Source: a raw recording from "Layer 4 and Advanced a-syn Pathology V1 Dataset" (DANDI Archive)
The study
Alpha-synuclein preformed fibrils, which seed Lewy-like aggregates, were injected into mouse primary visual cortex (V1), and neuronal calcium was imaged there in vivo: layer 4 in Scnn1a-Cre:GCaMP8s mice at 3-6 months, and Thy1-jRGECO1a mice at an advanced stage. The files do not say whether this mouse received fibrils or was a control.

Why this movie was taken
It is one of many recordings made to follow V1 activity after injection; this is a spontaneous activity run at 3 months in a live mouse. Two-photon imaging shows GCaMP8s, mainly in layer 4 excitatory neurons, which brightens when they fire; aggregates are not labelled. Left: fluorescence at fixed contrast. Right: the same field as dF/F above each pixel's 30th percentile in the clip, 0% (black) to +105% (white); fine speckle is noise and embossed edges are tissue motion. The clip is an excerpt (raw frames 1816-2415 of 3000, 10 per second), with four raw frames averaged per movie frame (0.4 s), 0-59.6 s. Frames were rigidly aligned and lightly smoothed (more on the right), with dim pixels damped there; brief events may be blunted. Bleaching was not corrected. Scale is not recorded; orientation may be rotated or mirrored.

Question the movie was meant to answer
What spontaneous calcium activity, if any, do the labelled V1 neurons show, and how is it distributed across cells and time?

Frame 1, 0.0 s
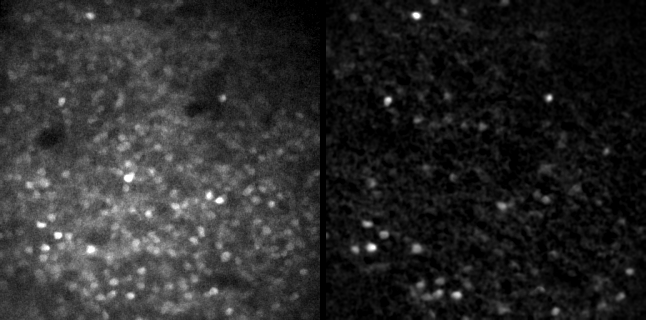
These are mainly layer 4 excitatory neurons of mouse primary visual cortex, packed as small round somata in a haze of labelled dendrites and axons; the dark gaps are probably blood vessels, which carry no GCaMP8s. In visual cortex generally, these cells receive visual input from the thalamus, excite one another and pass activity to layer 2/3, while local inhibition keeps firing sparse. When a neuron spikes, calcium enters through voltage-gated channels and binds GCaMP8s, and the soma stays bright until calcium is cleared and the sensor lets go. The run asks how these cells fire spontaneously. In other work, alpha-synuclein aggregates can disturb synapses and excitability, but this mouse's treatment is unknown and aggregates are unlabelled.

At this moment the network is sparsely active. Perhaps a dozen or two of the many visible somata are clearly above their own baseline: a loose group at the lower left, several below it, and three well-separated cells in the sparser upper tissue. Most neighbours are near baseline, so no population-wide burst is under way. Brightness alone is not firing: the brightest central soma barely registers in dF/F, probably because of high sensor expression or resting calcium, or persistent activity that raises its baseline. One frame cannot tell rising from decaying transients.

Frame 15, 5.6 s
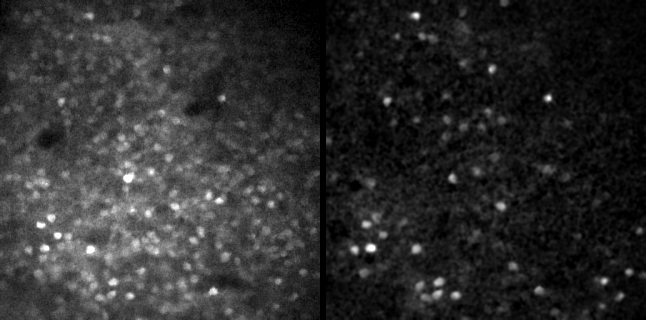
The active set grows modestly while most of its original members stay on, so activity here looks sustained and cell by cell rather than a network burst. The lower-left group and the three isolated upper neurons remain above baseline throughout. GCaMP8s signals from single spikes usually fade within about a second, so these cells are probably firing repeatedly; slow calcium clearance or a small focus shift that raises them above their clip baseline could also contribute.

Other neurons join at different times. An upper neuron and two lower-right ones are clearly up by about 3.6 s and still elevated at 5.6 s. One mid-field neuron fades by 2–3 s and then recovers, and the strongest lower-left cell dips to about three-quarters of its level by 1.2 s and rebounds by 4 s, as expected if firing pauses and resumes. The bright central neuron gains signal only along one rim while the field drifts slightly sideways, so that change is probably displacement rather than firing. The staggered, scattered onsets suggest changing local drive to individual cells, with no visible travelling wave.

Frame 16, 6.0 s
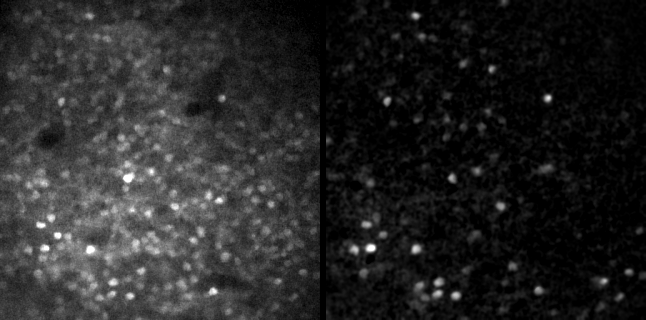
The active neurons barely change over this 0.4 s, which fits continued firing or calcium that has not yet been cleared. The strongest lower-left neuron, its neighbours, the group below them and the isolated upper cells all stay above baseline. The uppermost cell falls more than the rest, from about 100% to 75% above its baseline, so it may be firing less, but a single step is too short to show that its firing has stopped.

The haze of dendrites and axons also dims, but it does not dim alone. The whole field, from haze and ordinary somata to the probable vessel gaps that carry no GCaMP8s, loses about 5–6% by nearly the same factor. A fall in synaptic or axonal activity should spare or weaken some cells more than others, so a change in excitation light, light collection or the light path through moving tissue is the likelier cause. The drop is therefore no evidence of network quieting, and no new group of neurons is clearly recruited.

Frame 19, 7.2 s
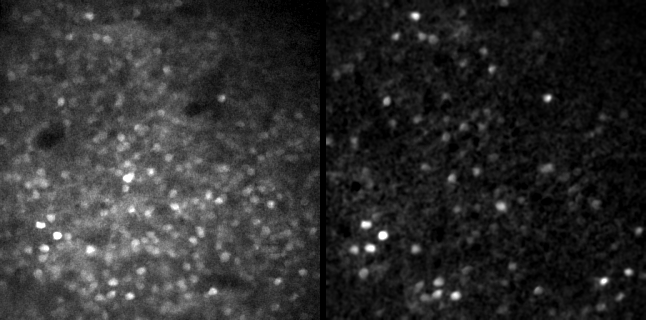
One neuron in the lower-left group probably fires a burst of spikes. It had been strongly elevated at 3.6–5.2 s, sinks to about half of the dF/F scale by 6.0 s, then climbs through 6.4 s and reaches the top by 6.8 s, where it stays. A single spike drives GCaMP8s up in well under 0.4 s, so this stepwise climb suggests calcium adding up over several spikes as the cell resumes firing. A focus shift is unlikely, because adjacent somata do not jump with it.

The cell just above it strengthens slightly later, by 6.8–7.2 s. Shared input or local excitation could link the two, but coincidence is possible. A distant lower-right neuron also rises, while the soma to the right of the group fades steadily, as expected if its firing slows and calcium is cleared.

Activity is therefore shifting among individual cells, with no network-wide burst. The field-wide dimming reverses completely by 7.2 s, in vessel gaps as well as haze, which again fits a change in detected light better than network quieting and recovery.

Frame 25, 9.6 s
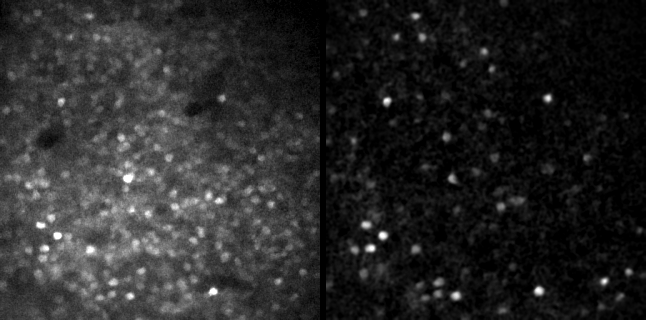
Activity passes from some neurons to others while the number of active cells stays roughly the same. A neuron near the bottom, beside a dark gap that is probably a vessel, is only modestly above baseline until 8.4 s, then climbs through 8.8 and 9.2 s to become one of the strongest cells. An isolated upper-left neuron starts climbing at about 8.4 s and stays up. These gradual rises suggest calcium building up over repeated spikes. The two cells lie far apart, so their near-coincidence could reflect shared input or chance.

Meanwhile the uppermost neuron fades after about 8.0 s, as do the upper cell of the lower-left group and a mid-field soma, probably because they fire less and calcium is being cleared. The neuron that burst earlier and its strongest neighbour remain high, so the group is not switching off together. The field as a whole dims about 3% by 9.6 s, ordinary somata along with haze, which exaggerates the smaller of these fades and says nothing specific about dendrites and axons. Nothing here looks like a network-wide burst.

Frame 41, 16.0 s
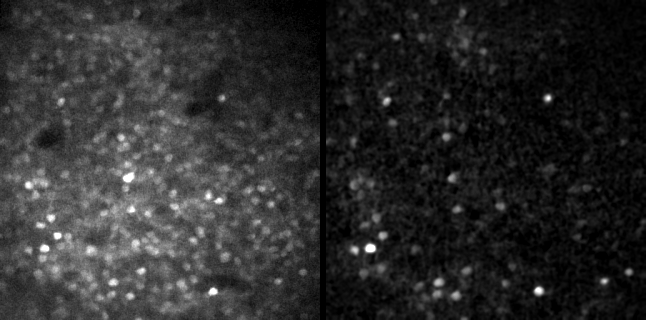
The lower-left group loses its shared high activity and comes to be dominated by one neuron. That cell stays at the top of the dF/F scale throughout, so it probably keeps firing at a high rate. Its neighbour above and to the right sinks gradually from near the top at 9.6 s to a moderate level, and the group's upper cell fades mainly after 12.8 s. These declines take seconds, longer than GCaMP8s usually needs to fade after firing stops, so the cells are probably slowing down rather than falling abruptly silent. Slow calcium clearance could contribute. A small soma just above the group strengthens modestly at about 14.4 s, and opposite changes so close together make a uniform focus shift an unlikely sole cause.

Elsewhere, a lower-right neuron fades to about 40% above baseline by 13–15 s, then jumps near the top of the scale within one 0.4 s step at 15.2 s, most simply a burst of spikes. The uppermost neuron weakens, while the isolated upper-right neuron and the one beside the probable vessel stay strong. A soma below the bright central cell becomes clearer by 14.0–16.0 s. Activity thus persists in a few cells as others drop out, without a network-wide burst.

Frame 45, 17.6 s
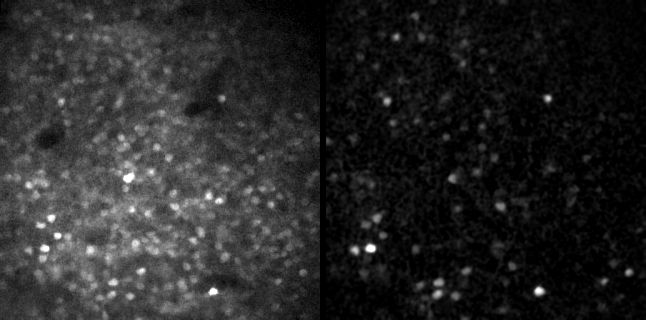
The same few neurons keep carrying most of the activity while weaker ones drop out. The dominant lower-left neuron stays at the top of the dF/F scale, and its left neighbour, the cell beside the probable vessel and the isolated upper-right neuron also hold, so they are probably still firing repeatedly.

The dominant cell's neighbour above and to the right keeps sinking. The soma below the bright central cell, which had only recently become clear, falls back mostly by 16.8 s, and a mid-field soma and a lower-right one also fade. Reduced firing followed by calcium clearance would explain this.

Several small somata up and to the right of the bright central cell emerge faintly at 17.2–17.6 s. Weak shared input could recruit them together, but the dark gaps also look sharper at 17.6 s, so a slight focus shift may have brought them into view. That makes coordinated firing only tentative, and no network-wide burst appears.

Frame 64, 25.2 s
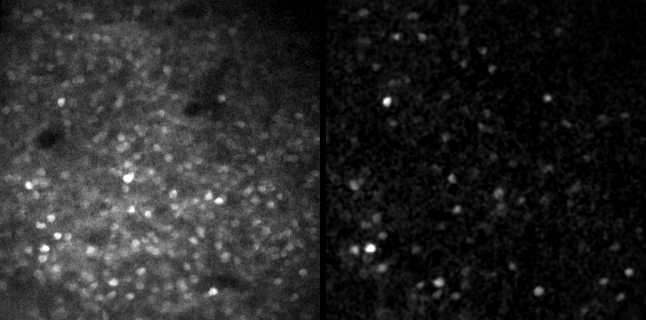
Activity keeps rotating through individual neurons over a small, persistent core. The isolated upper-left neuron is only moderately active until 20.8 s, then jumps to the top of the dF/F scale by 21.6 s and stays there, probably because it has begun firing repeatedly at a higher rate. Its upper-right counterpart weakens gradually. The cell beside the probable vessel falls to about half scale by 20–21 s, returns almost to the top at 22.0–22.4 s and falls again, so the long-active cells do not share one rhythm.

In the lower-left group, the dominant neuron dips slightly around 23 s and rebounds by 24.0 s. Its previously sinking neighbour flares near 21.6 s and is faint again by 24.0 s, as expected of a short burst followed by calcium clearance. The soma below the bright central cell reactivates, peaking near 24.0 s, one above it comes on at 21.6–22.8 s and fades, and a neuron toward the left edge steps up at 23.6–24.0 s and stays up, probably by starting to fire.

These staggered, opposite changes in a steady field favour cell-specific drive over a focus shift. The faint somata near the central cell mostly fade by 20.0 s, leaving their coordination unsupported.

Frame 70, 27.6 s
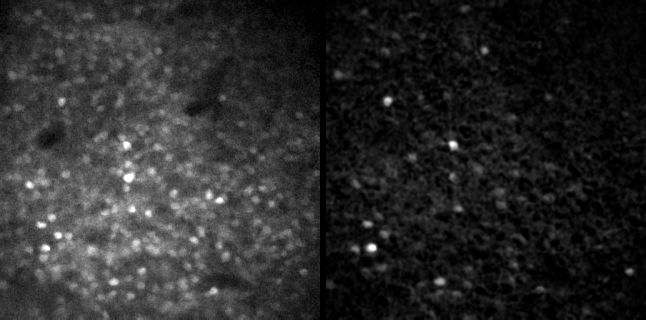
The cortex shifts under the microscope, and a neuron a short way above the bright central cell lights up in the same 0.4 s step. That cell is near baseline at 27.2 s and near the top of the dF/F scale at 27.6 s, as a burst of spikes reported by GCaMP8s could produce. However, embossed texture appears across the field, somata in general change more in this step than in any earlier one, and about five others brighten by 20–30%. A move of the focal plane could therefore bring part or all of this cell into view; its rise is the largest, but the timing does not separate firing from focus. If the mouse moved, arousal could also have changed cortical drive.

Slower turnover precedes this in a steady field. The upper cell of the lower-left group strengthens through 27.2 s, while an upper neuron and one near the left edge emerge by about 26.8 s. The isolated upper-right neuron and the one beside the probable vessel sink towards baseline, mostly before the motion, so reduced firing and calcium clearance are likely. The dominant lower-left neuron remains high, leaving the persistent core smaller.

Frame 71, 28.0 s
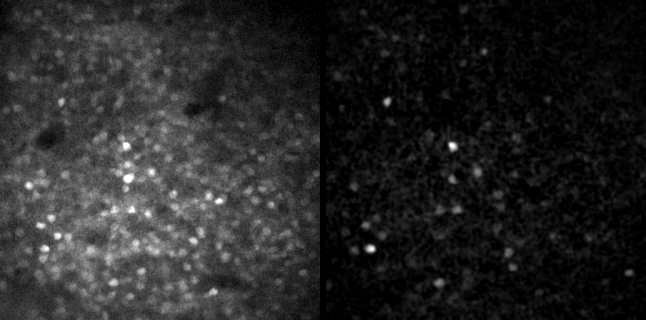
The neuron above the bright central cell stays near the top of the dF/F scale, so its abrupt onset was not a one-frame flicker. Persistence alone does not prove firing, because the tissue has not returned to its earlier position and a soma moved into the focal plane would stay bright too. Repeated spiking with calcium still high remains a reasonable reading of the largest change in the field.

Several other cells now rise modestly: one to the right of the bright central cell, one beside the soma below it, and a pair in the lower mid-field. Meanwhile, the uppermost active neuron, the left-edge cell and the upper cell of the lower-left group weaken, and a faint mid-field soma disappears. Shared input or arousal linked to movement could recruit some of these cells, but a shift in focal plane is at least as good an explanation for some somata appearing as others fade at the same moment. The bright central cell's crescent-shaped dF/F signal, with a dark spot beside it, is probably displacement rather than firing. The dominant lower-left neuron holds, and most cells remain near baseline, so recruitment is not established.

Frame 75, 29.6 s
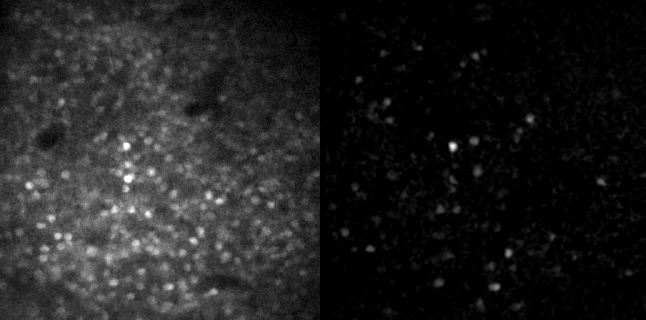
The bright set of neurons is rearranged as the tissue stays displaced, so silencing and refocusing are mixed here. The dominant lower-left neuron falls steadily from the top of the dF/F scale at 28.0 s to about a third of it by 29.6 s, while the isolated upper-left neuron halves by 28.8 s. A fall spread over several frames fits calcium clearance after spiking subsides. Yet compared with the seconds before the movement, roughly equal numbers of somata are brighter and dimmer, about 25 each of some 400, and even quiet somata have changed by several percent. Continued drift of the focal plane could therefore account for part of both declines, and a shared loss of drive or inhibition is only a guess.

The neuron above the central cell stays near the top, from repeated firing or a better-centred focus. Other cells follow their own courses: a lower mid-field neuron peaks near 28.8 s and then declines, one near the bottom climbs from 28.8 to 29.6 s, and one below the upper-right dark gap strengthens gradually. Such staggered changes leave room for cell-specific firing, but some newcomers have probably shifted into view. No network-wide burst follows the movement.

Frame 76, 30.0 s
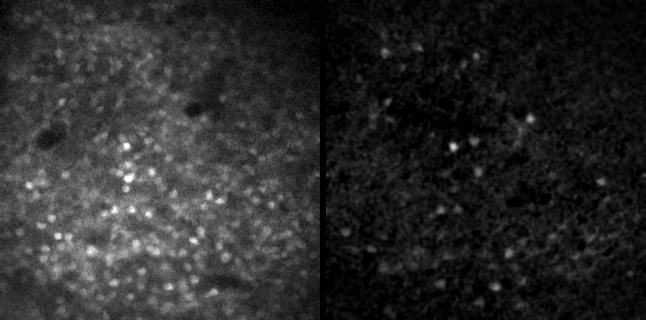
The same few neurons stay bright while the whole field returns to about its brightness of 27.6 s. The neuron above the central cell is still strong, from continued firing or from lying in the new focal plane; one upper-left soma strengthens and a lower-left one fades. With so few somata changing, this is not a network-wide burst.

The haze of dendrites and axons brightens by about 9% within 0.4 s, but ordinary somata rise about 7% and the probable vessel gaps, which carry no GCaMP8s, about 12%. A wave of thalamic or recurrent input should raise labelled dendrites and axons more than vessel gaps, so a change in detected light, or scattered light as the tissue moves, explains the rise better. The bright central cell's displacement crescent fades and curved edges appear at the lower right at the same moment, which confirms movement. A focus shift can also explain the faint branched streak, probably dendrite, beside the neuron below the upper-right dark gap. The rise therefore gives no good evidence of shared subthreshold input.

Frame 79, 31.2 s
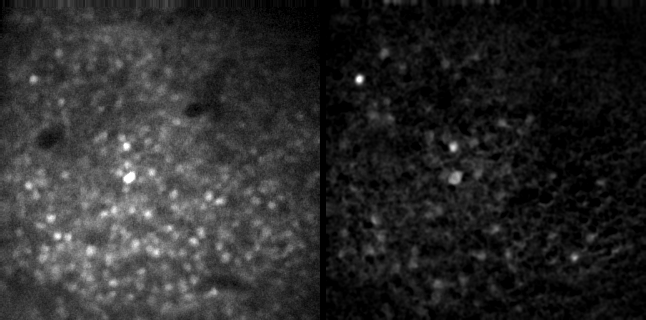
One upper-left neuron, near the field's edge, lights up abruptly. It is faint at 30.4 s, reaches the top of the dF/F scale by 30.8 s and stays there at 31.2 s, while its surroundings remain dark. A burst of spikes is the simplest reading, though the tissue is moving in these frames. A second upper-left neuron, the one that was strengthening at 30.0 s, peaks at 30.4 s and fades, so the two do not fire together; the isolated upper-left cell that was active before the movement stays low.

Tissue movement clouds the rest. At 30.4 s several lower-left and lower mid-field somata brighten together, and most fade by 31.2 s. Shared input could recruit them briefly, but a passing focus shift could do the same, and the image is blurred by 31.2 s. The bright central cell, previously only a displacement crescent, now rises across its whole soma, most strongly on its upper-right side, where a second soma may overlap it. It could be firing, but it also looks larger and the small soma below it dims, so a focal change is at least as likely. The neuron above it holds.

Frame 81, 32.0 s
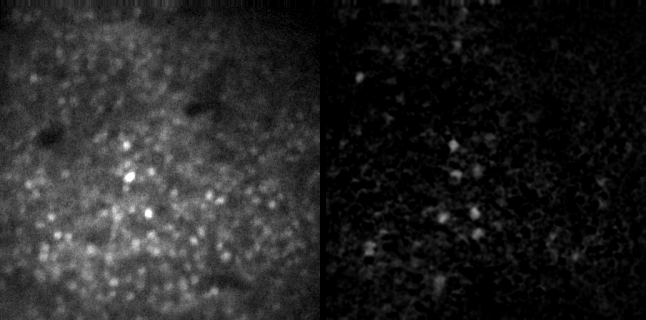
A neuron below and to the right of the bright central cell lights up by 31.6 s, as a burst of spikes would make it do. It becomes one of the brightest somata in fluorescence and remains up at 32.0 s. Two close neighbours, one to its left and one below, are weaker at 31.6 s and clearer at 32.0 s. Shared input or local excitation could recruit this trio in sequence, but all three emerge while the tissue is still moving, and a thin process, probably a dendrite, appears below the left neighbour as it brightens, so some of them may have shifted into focus.

The upper-left neuron near the field's edge holds through 31.6 s and then drops by more than half at 32.0 s, and the neuron above the central cell weakens too. The 32.0 s frame is the most blurred so far, with somata smeared across the field, so both drops are more likely movement than the end of firing. The central cell returns to a crescent, which strengthens the view that its recent rise was mostly displacement. Any recruitment remains local.

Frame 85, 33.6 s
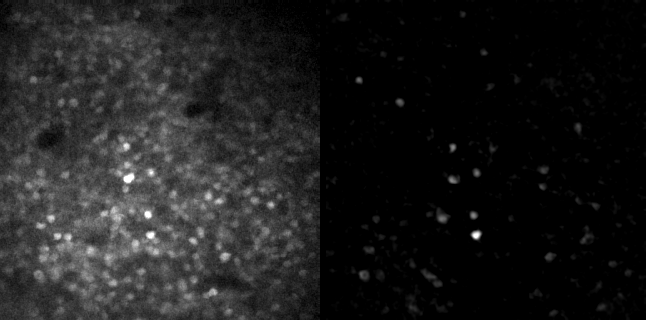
The lower neuron of the recently emerged trio takes over as the strongest cell, probably by firing a burst of spikes. It is moderate at 32.0–32.4 s, reaches the top of the dF/F scale by 32.8 s and stays there, while the cell just above it strengthens briefly and then fades. Shared input or local excitation could link them, but their different time courses suggest separate firing. The image also sharpens over these frames, so refocusing may add to the rise, although few somata change as much.

The upper-left neuron near the edge rebounds at 32.4 s, as soon as the blur clears, before fading over the next second, so its drop at 32.0 s was not a real end to its burst. Another upper-left soma, separate from the isolated cell active before the movement, appears faintly by 33.2–33.6 s, and a few right-side somata rise weakly.

The field sinks by about 7% between 32.4 and 33.6 s, in ordinary somata and vessel gaps as much as in the haze. That points to less detected light rather than less dendritic and axonal activity, and it lowers every cell's dF/F. Signal remains concentrated in a few cells, without a network-wide burst.

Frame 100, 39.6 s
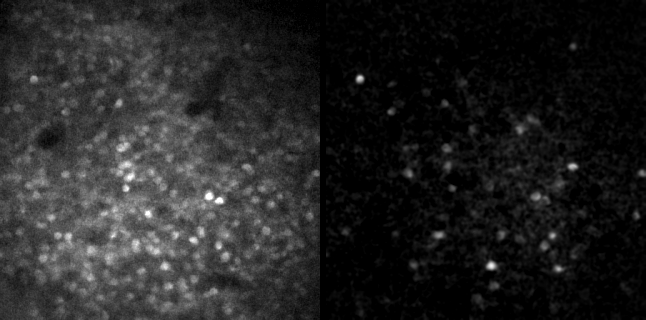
A different set of neurons stands out by 39.6 s, but displaced tissue and a field-wide dimming separate it from the earlier one, so the network cannot be said to have fallen silent and switched. Between 32.8 and 35.6 s the field loses about 15%, somata and vessel gaps included, and it regains most of that in one 0.4 s step at 36.0 s. That pushes most cells below their clip baseline and makes an apparent lull whatever they do. The lower neuron of the trio falls further than the field, so waning firing and calcium clearance, or focus, probably act there.

The upper-left neuron near the edge returns by 36.8 s and stays strong, joined by an upper mid-field neuron that later weakens and a lower-right one. A neuron near the bottom is faint at 37.6 s but among the strongest at 38.4 s, probably from a burst of spikes, and it stays high while its surroundings remain dark.

By 39.6 s more scattered somata rise, including a bright adjacent pair, and light also increases slightly, most right of centre. Even quiet somata now differ from their early brightness by about 8%, so the focal plane has changed; some newcomers may owe their signal to it. Most rise only weakly, short of a network-wide burst.

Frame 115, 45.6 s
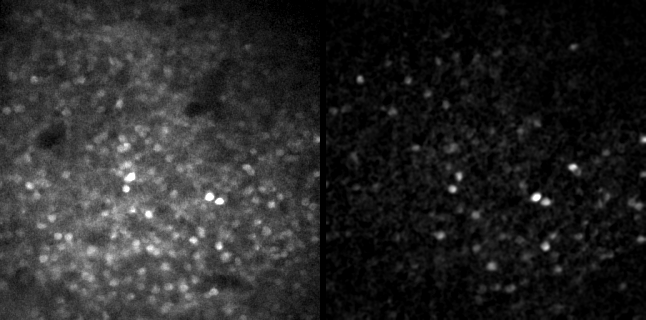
One neuron of the adjacent bright pair right of centre probably enters sustained, repeated firing. Its soma is only moderately above baseline at 39.6 s, reaches the top of the dF/F scale by 40.8 s and stays there to 45.6 s, far longer than one GCaMP8s transient should last. Its partner rises more weakly and strengthens by 42.4–44.8 s. Shared input or local excitation could link them, although light spilling over from the brighter cell may contribute. The pair holds while the haze dims around 41.6 s and recovers, so a field-wide change in light is an unlikely cause, and few somata rise nearly as much as the field settles.

Other cells change independently. The strong neuron near the bottom drops to moderate by 40.8 s, and the upper-left edge neuron fades in steps after about 43 s, probably as firing slows. The small soma below the bright central cell strengthens by 43.6 s, and a lower-right one by 44.8–45.6 s. A compact spot on the upper-right side of the central cell brightens by 44.8 s and holds; it may be a second soma overlapping the first, active or shifted into focus. A few sustained neurons again dominate, with no network-wide burst.

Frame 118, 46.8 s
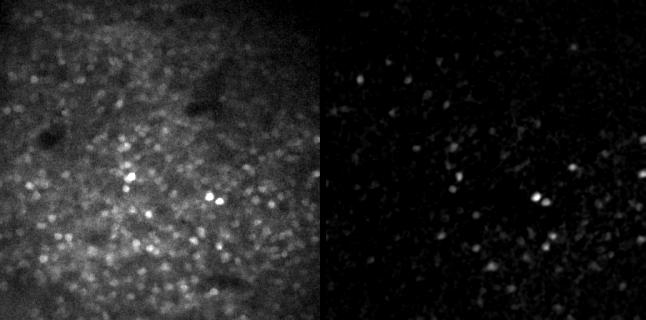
The brightest neurons go separate ways as the long-firing one persists. The brighter neuron of the right-of-centre pair stays at the top of the dF/F scale, so it is probably still firing repeatedly; its partner only weakens slightly. The neuron to the right of the pair fades from strong to moderate, and the small soma below the bright central cell declines step by step, as expected if firing slows and calcium is cleared.

Two cells go the other way. A neuron at the right edge climbs to among the strongest by 46.4 s and holds, probably after a burst of spikes. In the lower right, a soma strengthens just as its close neighbour weakens, so these two are not firing together.

The field dims by about 4–5% at 46.8 s, equally in haze, ordinary somata and vessel gaps. Less detected light explains this better than quieter dendrites and axons, and it makes activity look more restricted than it is. A thin process, probably a dendrite, shows above the pair and the spot beside the central cell wavers, so slight movement may add to some fades.

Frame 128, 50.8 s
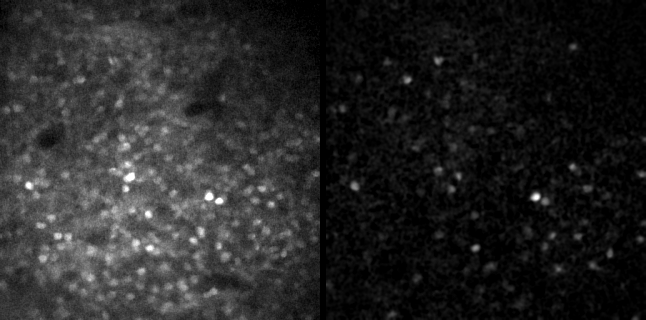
One neuron keeps firing while lesser members of the active set turn over around it. The brighter cell of the right-of-centre pair stays at the top of the dF/F scale, now about 10 s after reaching it, so it is probably still spiking repeatedly. Its partner settles to a weaker level, showing that the two are not locked together.

Two upper-left neurons strengthen by 47.6–48.0 s and remain up, while a third, farther left, fades over the same step and only partly recovers. The right-edge neuron declines by 48.8 s, and the lower-right neighbours and a soma near the bottom mostly fade by 50.0 s, as expected if firing slows and calcium is cleared.

A left-edge neuron, weakly active since about 48.8 s, doubles its dF/F over 50.4–50.8 s, probably with a burst of spikes. A few weaker somata emerge with it, including one beside the bright central cell. The field brightens only slightly then, by 1–4% and no less in vessel gaps than in cells, so it is not evidence of shared input, and a small focus shift could contribute to the weaker somata. Recruitment remains sparse.

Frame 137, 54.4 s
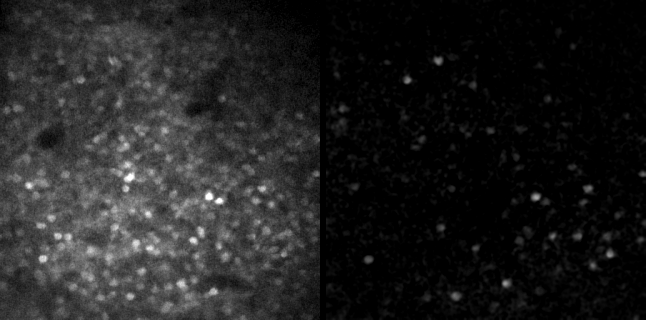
The long-firing neuron of the right-of-centre pair probably begins to slow. It leaves the top of the dF/F scale after 51.2 s, about 11 s after reaching it, dips to roughly three-quarters by 52.4–52.8 s, rebounds near the top at 53.6 s and falls again by 54.4 s. Such dips and recovery suggest intermittent firing as calcium is cleared between bouts. Its weaker partner fades too, so shared drive may be waning, though less spillover from the bright cell could also explain this.

The left-edge neuron, which stepped up at 50.4–50.8 s, is already faint by 52.0 s, as expected of a short burst followed by calcium clearance. The small somata around the bright central cell fade with it while the whole field dims slightly, so their joint appearance may have been brief shared input or a passing focus shift.

New activity is scattered: a lower-left soma emerges by 52.0 s and holds, one near the bottom emerges at 52.8 s and strengthens by 54.4 s, and another bottom neuron and two lower-right ones are stronger by 54.4 s. The two upper-left neurons persist, one dipping around 52.0–52.8 s before recovering. These staggered changes again favour cell-specific firing over a network-wide burst.

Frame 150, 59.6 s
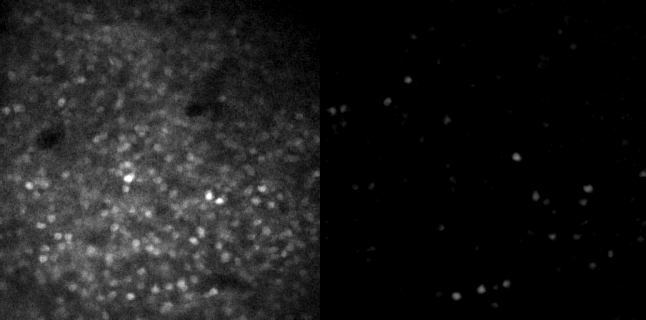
A row of neurons near the bottom probably fires together as the long-active neuron of the right-of-centre pair winds down. That neuron fades gradually from about 56 s to weak by 59.6 s, so its slowing continues. In the bottom row, two somata active at 54.4 s are weak by 56.8 s, then rise at 58.4–58.8 s with new cells between them. Three stay up at 59.6 s although the whole field, vessel gaps included, has lost about 10%. Several somata elsewhere rise and almost none fall at 58.4–58.8 s, unlike the mixed gains and losses of the earlier displacement, so brief shared input fits better than focus alone; slight motion and a 5–6% gain in overall light inflate it.

A neuron above the pair jumps at 58.4 s and holds, probably after a burst, and one upper-left neuron that had dipped recovers in the same step. Another upper-left neuron fades out, a third emerges nearby, and the lower-left soma is faint by 58.0 s.

Across the minute, some cells show brief bursts and others seconds-long elevations, with no network-wide burst. The change in membership after 27.6 s is partly a change of focal plane, and nothing here can be attributed to alpha-synuclein.

